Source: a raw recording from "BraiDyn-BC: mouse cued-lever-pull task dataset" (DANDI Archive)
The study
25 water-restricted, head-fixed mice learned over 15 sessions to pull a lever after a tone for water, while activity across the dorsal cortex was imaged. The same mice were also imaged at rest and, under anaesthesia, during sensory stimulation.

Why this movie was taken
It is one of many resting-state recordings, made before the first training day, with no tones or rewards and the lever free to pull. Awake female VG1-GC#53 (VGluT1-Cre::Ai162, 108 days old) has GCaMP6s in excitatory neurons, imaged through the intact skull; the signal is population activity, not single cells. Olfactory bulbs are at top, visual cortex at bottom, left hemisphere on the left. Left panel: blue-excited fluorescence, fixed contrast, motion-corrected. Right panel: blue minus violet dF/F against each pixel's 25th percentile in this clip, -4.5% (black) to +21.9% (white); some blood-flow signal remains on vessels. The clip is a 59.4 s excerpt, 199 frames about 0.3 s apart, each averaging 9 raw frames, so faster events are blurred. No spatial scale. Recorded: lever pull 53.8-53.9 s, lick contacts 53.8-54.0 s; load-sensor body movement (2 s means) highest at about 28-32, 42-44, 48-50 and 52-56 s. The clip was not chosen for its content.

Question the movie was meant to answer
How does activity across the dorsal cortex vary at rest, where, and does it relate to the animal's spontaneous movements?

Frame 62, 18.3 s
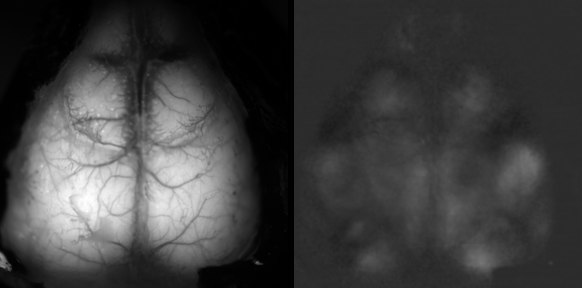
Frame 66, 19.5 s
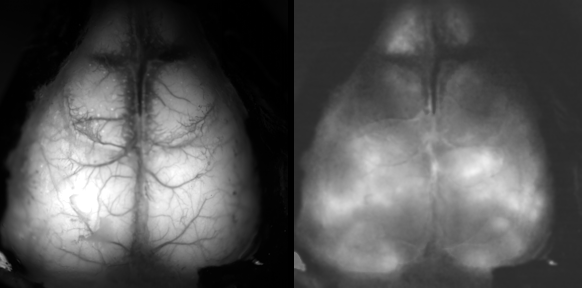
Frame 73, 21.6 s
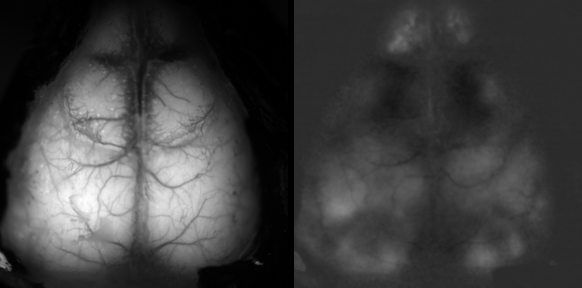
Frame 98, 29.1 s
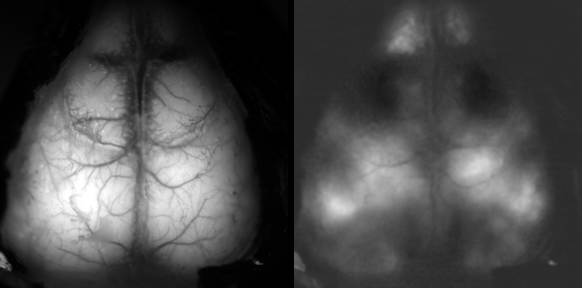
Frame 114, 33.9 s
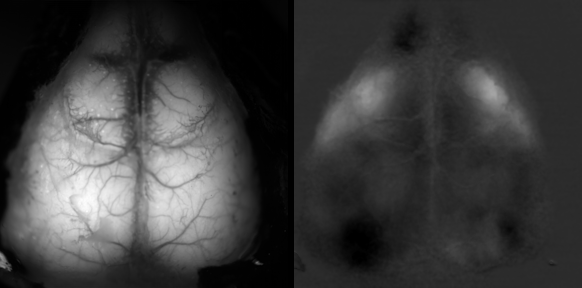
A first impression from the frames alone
A third recurring network, frontal–lateral–posterior visual, appears in quiet moments and comes before large transitions. Seen: at 18.3–18.6, 27.0 and 45.0 s the same three parts light together weakly. They are small medial frontal foci, a lateral focus (right-dominant except at 27.0 s, when it is paired) and a small posterior visual spot that is clearest on the right. At 37.2 s a similar set appears, with a less exact visual spot. The notes name only two main networks and treat these foci separately. A large event follows each time within about 1 s: the surge at 18.9 s, the surge at 27.9 s, the posterior burst at 45.3 s and frontal activity at 38.1 s. Known: whisker sensory and motor cortex are reciprocally connected. Inference: this could be a whisking or orienting state that often precedes a change of network, with the visual spot as a higher visual or peripheral-field partner. Large events are common, so the timing could be chance.

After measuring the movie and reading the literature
Front and side cortex pair, not a trio
In resting mice, small spots at the front and sides of the cortex on both sides tend to be active together, which looks like the familiar link between touch and movement areas, while the visual spot joined them clearly only twice in one movie and the pattern was not shown to predict large events.

Missing or negative tests first. Whether the pair follows whisking or orienting could not be tested: no face video, atlas or sensory map was available, only one minute per movie. The test that the trio precedes large events came out null (p 0.19; pair p 0.12). The test that the visual spot belongs came out against it in 5 of 5 other movies.

The picture itself is real at two of the four reported times, 17.7-18.6 s and 26.4-27.3 s, where paired medial frontal, lateral and posterior visual spots stand out and the two maps agree (r 0.87). At 37.2 s the pair is there but the match is partial; at 45.0 s it is near average.

Over the clip the set divides. Medial frontal and lateral cortex vary together once four other regional signals are removed (r 0.66; raw 0.44). The pair returns in four of five other movies, from the same mouse on two later days and two other mice. The exception, rec_16131032, is negative with one seed position and positive (0.44) with another, so it is unresolved. The coupling is spatially specific: where it is present, medial frontal cortex ranks at the 95th-97th percentile of distant pixels, the visual spot at the 20th-79th. The visual spot has small positive partial correlations in this clip (0.30, 0.19), which speak for the reader, but they are negative with only the global signal removed, in all six movies.

Large events are frequent: 44-67% of quiet frames are within 1.2 s of one. Two of four hindlimb surges in this clip followed the map; none of nine surge onsets in the two registered same-mouse movies did. Both clear maps fall between a fading frontal event and a surge, but only two of ten frontal offsets gave the map, so this is no rule.

Could processing make it? Averaging nine raw frames hides order below 0.3 s. The 25th-percentile baseline fixes each pixel's zero and can change how a single map looks, but not correlations over time. The one-minute excerpt limits the event count to two. Blood-flow subtraction is imperfect, but the spots are off the large vessels and repeat across mice. Regression may inflate the coupling.

The likeliest account, inferred from position, is the known lateral somatosensory to frontal motor link, reported for barrel and motor cortex of both hemispheres in PMC5328594 and in seed maps in PMC4909937. The dataset paper's passages read do not report resting networks. What is left as new is two moments in one clip. The claim covers four mice at most.

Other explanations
1) A true three-part network that precedes transitions (about 7%). For: two near-identical maps (r 0.87); partial mF-pv 0.30, lat-pv 0.19 here; four hand-picked waits shorter than in quiet frames (p 0.025-0.06). Against: 0 of 5 other movies join pv; pv not beyond chance with the pair intact; index-defined timing null; 2 of 4 surges lack the map.
2) The map is what is left between a fading frontal event and a starting surge (about 25%; could be part of the explanation). For: both clear maps fall in such a gap: at 17.7-18.6 s alF fell from 3.0 to -0.4% while right lateral stayed at 6-7%. Against, as a general rule: only 2 of 10 frontal offsets gave a map above 0.7, and the offset at 52.5 s led to a surge without it (0.28); at 37.2-37.8 s the pair rises before the frontal event.
3) Blood flow, motion or display scaling (about 3%). For: vessel lines at 45.3 s. Against: focal, bilateral, repeated in other mice. The violet channel was not available separately.
4) Correlation made by the regression (about 10%). For: partial r (0.66) exceeds raw (0.44); other3's sign depends on the seed. Against: raw and global-only mF-lat are positive in 6 of 6 movies (raw 0.44-0.91, global-only 0.28-0.82), though raw values include global activity.

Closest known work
Nearest: PMC5328594 (opened in passages). Wide-field GCaMP maps of spontaneous activity, triggered on barrel-cortex spikes or by correlation, show barrel and motor cortex of both hemispheres together, attributed to cortico-cortical projections. Same: a bilateral lateral-frontal pair. Differs: spike-triggered; no visual spot or prediction of large events in the passages read.
PMC4909937 (opened in passages): barrel seeds link to motor areas and V1 seeds to anterior cingulate in head-fixed GCaMP mice. Same: barrel-motor link, separate from the visual one. Differs: average connectivity, not moments.
PMC11116703 (opened in passages): group ICA gives somatosensory, motor and visual components; no frontal-lateral-visual component in the passages read.
PMC8285666 (abstract opening only, a check, not opened): whisker-evoked excitation of secondary whisker motor cortex with reduced orofacial activity, in a task.
PMC6608481 (cited by the source; not in the collection): title only, reciprocal connections of somatomotor cortex.
Left as new: only the two moments when a visual spot joins the pair.

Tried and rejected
Three-way coactivity with independent shifts looked significant (p 0 to 0.0022); keeping the pair intact removed it. Local-contrast correlations of 0.77-0.82 were not relied on, because the surrounds may overlap. A first idea that the visual spot was tonically raised was dropped: it ranged from -0.9 to 11.2% between 17 and 28 s. The sequence idea was cut after 2 of 10 frontal offsets. Local-contrast seed maps in other2 and other5 were broad, so partial maps were used. In other mice frontal and visual positions were placed by vessel landmarks.

